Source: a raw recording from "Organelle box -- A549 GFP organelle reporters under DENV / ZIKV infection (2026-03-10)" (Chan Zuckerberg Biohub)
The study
Live A549 human lung adenocarcinoma cells, each well carrying one GFP-tagged organelle marker, were imaged in 3D every 6 h on a spinning-disk confocal, in two uninfected wells, one dengue-infected well and one Zika-infected well. The collection pairs organelle reporters with label-free phase across these conditions.

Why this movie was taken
It is one of 16 Zika fields (well D2) for the chromatin marker, not chosen for what it shows; it may be uneventful. Left panel: GFP-tagged H2BC21, a marker for chromatin, as the archive's maximum projection, which may not span the cells' whole depth (gamma 0.7; the brightest parts can saturate). Right panel: label-free phase of the same field, one plane, reconstructed from brightfield. Scale 0.353 µm per pixel. Four frames, at 0, 6, 12 and 18 h after the first; filming began a few hours after virus was added, exact delay and dose not given. No channel reports which cells are infected. Cells can move, divide or detach unseen between frames. Bleaching, drift and focus are uncorrected. Fields of one well may overlap and are not independent replicates.

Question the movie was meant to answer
Do chromatin, cell shape and cell number change over 18 h in a Zika-exposed well, and how does this compare with uninfected and dengue wells?

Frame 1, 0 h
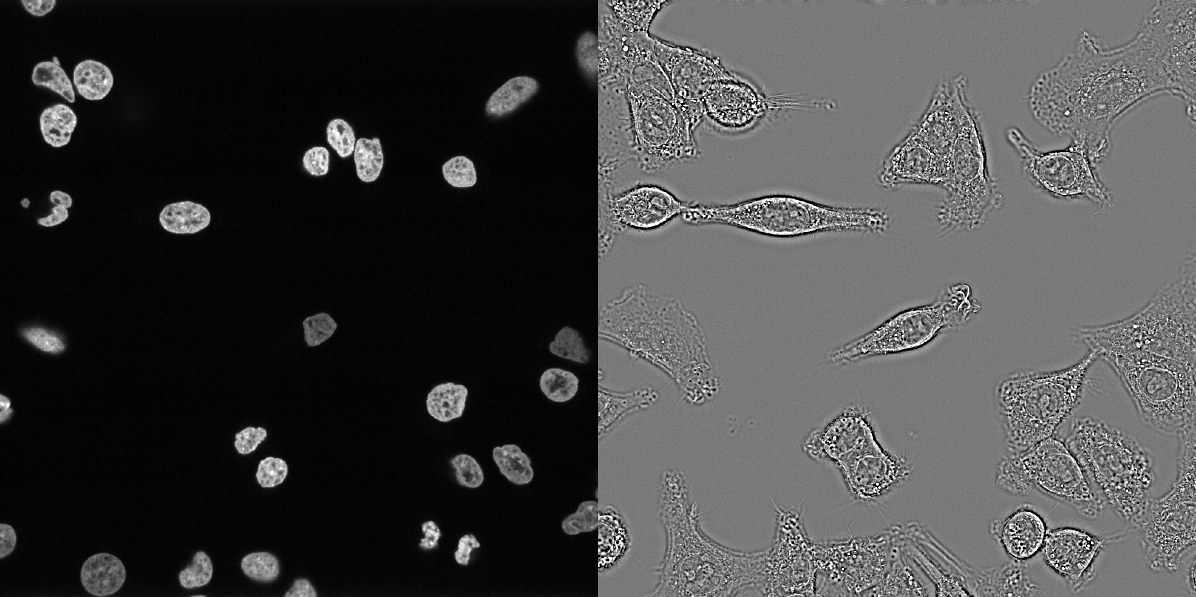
These A549 cells, an epithelial-derived lung adenocarcinoma line, carry H2BC21-GFP, a core histone built into nucleosomes, so the reporter follows DNA packing. Zika is an RNA virus that replicates on remodelled ER membranes in the cytoplasm. Any chromatin change should therefore be indirect, through cell-cycle disturbance, nuclear deformation by a swollen perinuclear ER, or death with condensed, fragmenting nuclei. The series asks whether these changes, or cell loss, appear over 18 h.

At this point the population looks mostly healthy and is growing below confluence. Most nuclei are in interphase, with fine-textured chromatin, dense foci of probable heterochromatin, and dark holes where nucleoli exclude H2B. Cells are spread with thin margins or stretched into spindles, as expected for motile cells with free space. Division is continuing: near the lower edge, two small, compact, irregular nuclei sit in adjoining rounded cells, most likely daughters just out of mitosis, and another close pair of small nuclei may be slightly older sisters.

One spindle-ended cell has a bent, lobed nucleus and a separate chromatin speck, possibly a micronucleus. Chromosomally unstable A549 cells can make these without virus, and no channel marks infection, so I would not attribute it to Zika. Dimmer nuclei may simply express less reporter.

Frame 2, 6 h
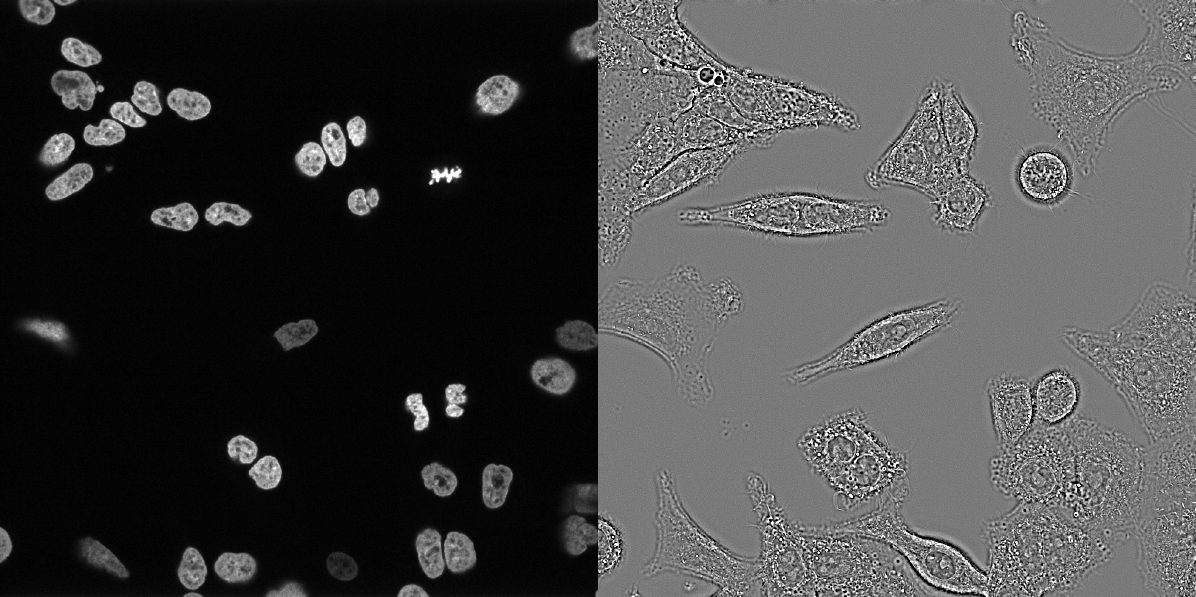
The population is cycling: cells entered, completed and recovered from mitosis during these 6 h, so any Zika infection here has not stopped division overall. An isolated cell near the upper centre-right, previously spread, has rounded up, and its chromatin is packed into a very bright, ragged plate, probably late prometaphase or metaphase seen edge-on. Lower down, one interphase nucleus of about 180 µm² has been replaced by two irregular nuclei of about 90 µm² in adjoining cells, most likely new daughters. The triangular group of three cells now has four: its large right-hand nucleus has given way to two small ones, one of them notched, in separate cells, probably another division. The earlier daughters near the lower edge have about doubled in nuclear area and share spread cytoplasm, supporting that reading: chromatin decondensed as they re-entered interphase.

The long spindle cell's outline now holds two indented nuclei with a narrow seam between them, probably unseparated sisters, although binucleation is possible. Nuclei rise from about 30 to 39. Part of this is division and migration, but in the crowded upper-left group a rounded cell that showed only a faint chromatin haze at 0 h has been replaced by several nuclei, so chromatin above or below the imaged depth has also come into view. One large, lobed nucleus there has a small chromatin bud, again not specific to virus. I see no clearly pyknotic or fragmenting nuclei.

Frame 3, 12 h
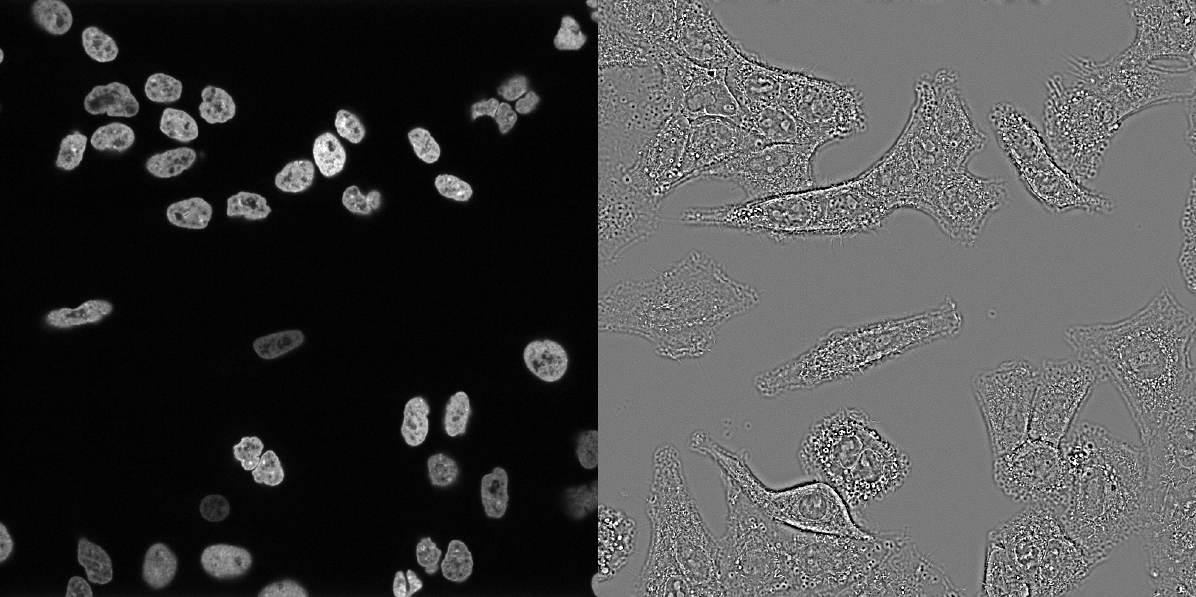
The population keeps cycling. The cell caught with a metaphase-like plate has divided, and two smooth, oval nuclei now lie in its place within an elongated outline, so its chromosomes segregated and decondensed within 6 h. The previous lower-right daughters have larger, smoother nuclei in spread cells, again fitting return to interphase. No mitotic plate is visible now, but mitosis is brief, so four snapshots cannot show arrest.

The new abnormality is near the upper right, where about four small, irregular chromatin bodies replace one large nucleus, two of them at the edge of a newly retracted, granular cell body. Their interphase-like texture argues against apoptotic condensation. A multipolar or failed mitosis is likely, though lobed new daughters remain possible. Zika disturbs mitosis in neural progenitors, but such errors also occur without virus (PMC5180086).

The spindle cell's two nuclei still share an outline with a faint seam between them, so binucleation and unseparated sisters both remain possible. Below it, a compact cell holds paired nuclei, one increasingly crinkled. Its outline was pinched at the waist at 0 h and no longer is, and the nuclei have drawn from about 14 to 10 µm apart, so a cleavage furrow may have relaxed and left one binucleate cell. Cells are also moving: a spindle-shaped cell with a very dim nucleus has probably crawled about 50 µm along the lower group. At the lower edge, the left nucleus of the 0 h daughters has shrunk and gained a bud, with no bright condensation. There is no pyknosis or obvious cell loss.

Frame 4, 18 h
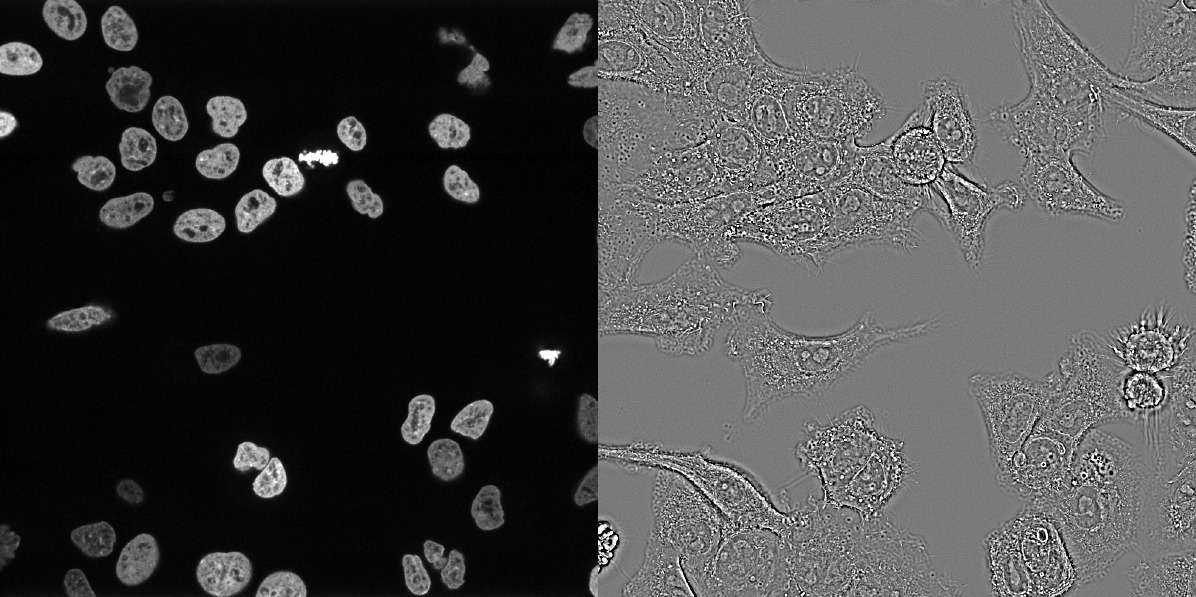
The population is still dividing at 18 h. In the central group, a rounded cell holds intensely packed chromatin in a ragged plate, probably metaphase seen edge-on. At the far right, a large interphase nucleus has given way to a compact, very bright bar in the upper of two touching round cells with retraction fibres. The bar covers only about half the plate's area and lies across the axis joining the cells, and the lower cell shows a faint out-of-focus chromatin haze. Late mitosis is therefore likely, with the sister set outside the projected depth; apoptosis is the weaker alternative.

The four upper-right bodies are now two blurred, irregular masses joined by a thin chromatin strand, as a chromatin bridge between incompletely separated chromosomes would appear. A small body in the left group is probably a micronucleus, possibly the speck already present at 0 h. In the compact cell both nuclei still share one outline, and the line between them follows the edge of one nucleus, so binucleation remains plausible. The lone spindle cell broadened and its nucleus shortened from about 19 to 17 µm, as cytoskeletal tension would predict.

Stress or death now appears locally. At the left margin, a cell has shrunk into refractile blebs and its nucleus has become dim and deeply lobed, so it is probably dying. At the lower edge, the two nuclei of the 0 h daughters have shrunk from about 280 µm² together at 6 h to 150 and crumpled in a compact cell, beside a new vacuole-like body. They did not brighten, so this is deformation rather than pyknosis. The vacuole cluster in a neighbouring cell has been there since 6 h. None of this is specific to Zika, and without net nuclear loss no clear virus effect emerges here; the control and dengue wells are needed for comparison.

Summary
The reporter histone is built into nucleosomes, so it follows chromatin as A549 cells condense it for mitosis and unpack it afterward. At 0 h most cells are in interphase, with open space around them and one likely pair of new daughters. By 6 h, an isolated rounded cell carries a metaphase-like plate, and single nuclei in two other groups have each become two small ones. By 12 h the plate has given way to two smooth nuclei, and by 18 h these are larger and lie in more spread cytoplasm, so exit from mitosis was completed. Near the upper right, a large 6 h nucleus is replaced by about four chromatin bodies at 12 h, then by two blurred masses joined by a thin strand at 18 h, probably from abnormal segregation. At 18 h another cell has a plate, and a far-right pair of round cells is probably in late mitosis, one chromatin set lying out of focus. One cell at the left margin is probably dying at 18 h. Visible nuclei rise from about 30 to 45, through division, migration and some nuclei coming into the imaged depth, while the cells spread and form larger groups.

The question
The movie answers this partly. Chromatin changes, but mostly through the cell cycle: condensation at 6 and 18 h, and decondensation at 12 h. The exceptions are the fragmented nucleus, one shrunken pair of nuclei and one probable death, too few to show a virus effect. Cell shape changes through mitotic rounding, re-spreading and migration, with vacuole-like bodies in a few cells from 6 h on. Number rises, but nuclei lying wholly inside the field stay level from 12 to 18 h, so the last step depends on the margins. The movie alone cannot make the comparison. In three uninfected fields from the same experiment, nuclei also rose about 1.5-fold, and granular paired cells, vesicle clusters and a four-body nucleus occurred there too. These are single fields, not replicates, and the one dengue field checked was too dim at 18 h to compare. Without an infection marker these may be largely uninfected cells. Slower division could also go unnoticed at 6 h intervals.

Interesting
1. The upper-right nucleus divides into several bodies between 6 and 12 h, and a thin strand links what remains at 18 h. This could reflect multipolar mitosis or a chromatin bridge with failed cytokinesis. I am moderately confident that segregation was abnormal, but not that Zika caused it, since four similar bodies followed a mitosis in an uninfected field. Imaging every 5 min with a centrosome marker, then staining for viral antigen, would test both.

2. The compact cell's two nuclei draw from about 14 to 10 µm apart by 12 h as its pinched waist disappears, and they still share an outline at 18 h. This suggests a furrow that relaxed, leaving a binucleate cell. The long spindle cell is more ambiguous, because a seam lies between its nuclei. Confidence is low to moderate. A membrane label with midbody staining would separate these possibilities, and the next division would show the consequence.

3. The lower-edge daughters' nuclei expand by 6 h, then lose almost half their combined area by 18 h and crumple, beside a new vacuole-like body; a neighbour has held a vacuole cluster since 6 h. Zika can drive ER-derived vacuolation (PMC6971992), but retraction into a taller cell, macropinosomes, swollen endosomes or an engulfed cell would also fit, so a viral origin is only a guess. ER and endolysosomal markers, combined with viral envelope staining and counts in matched uninfected wells, would distinguish them.

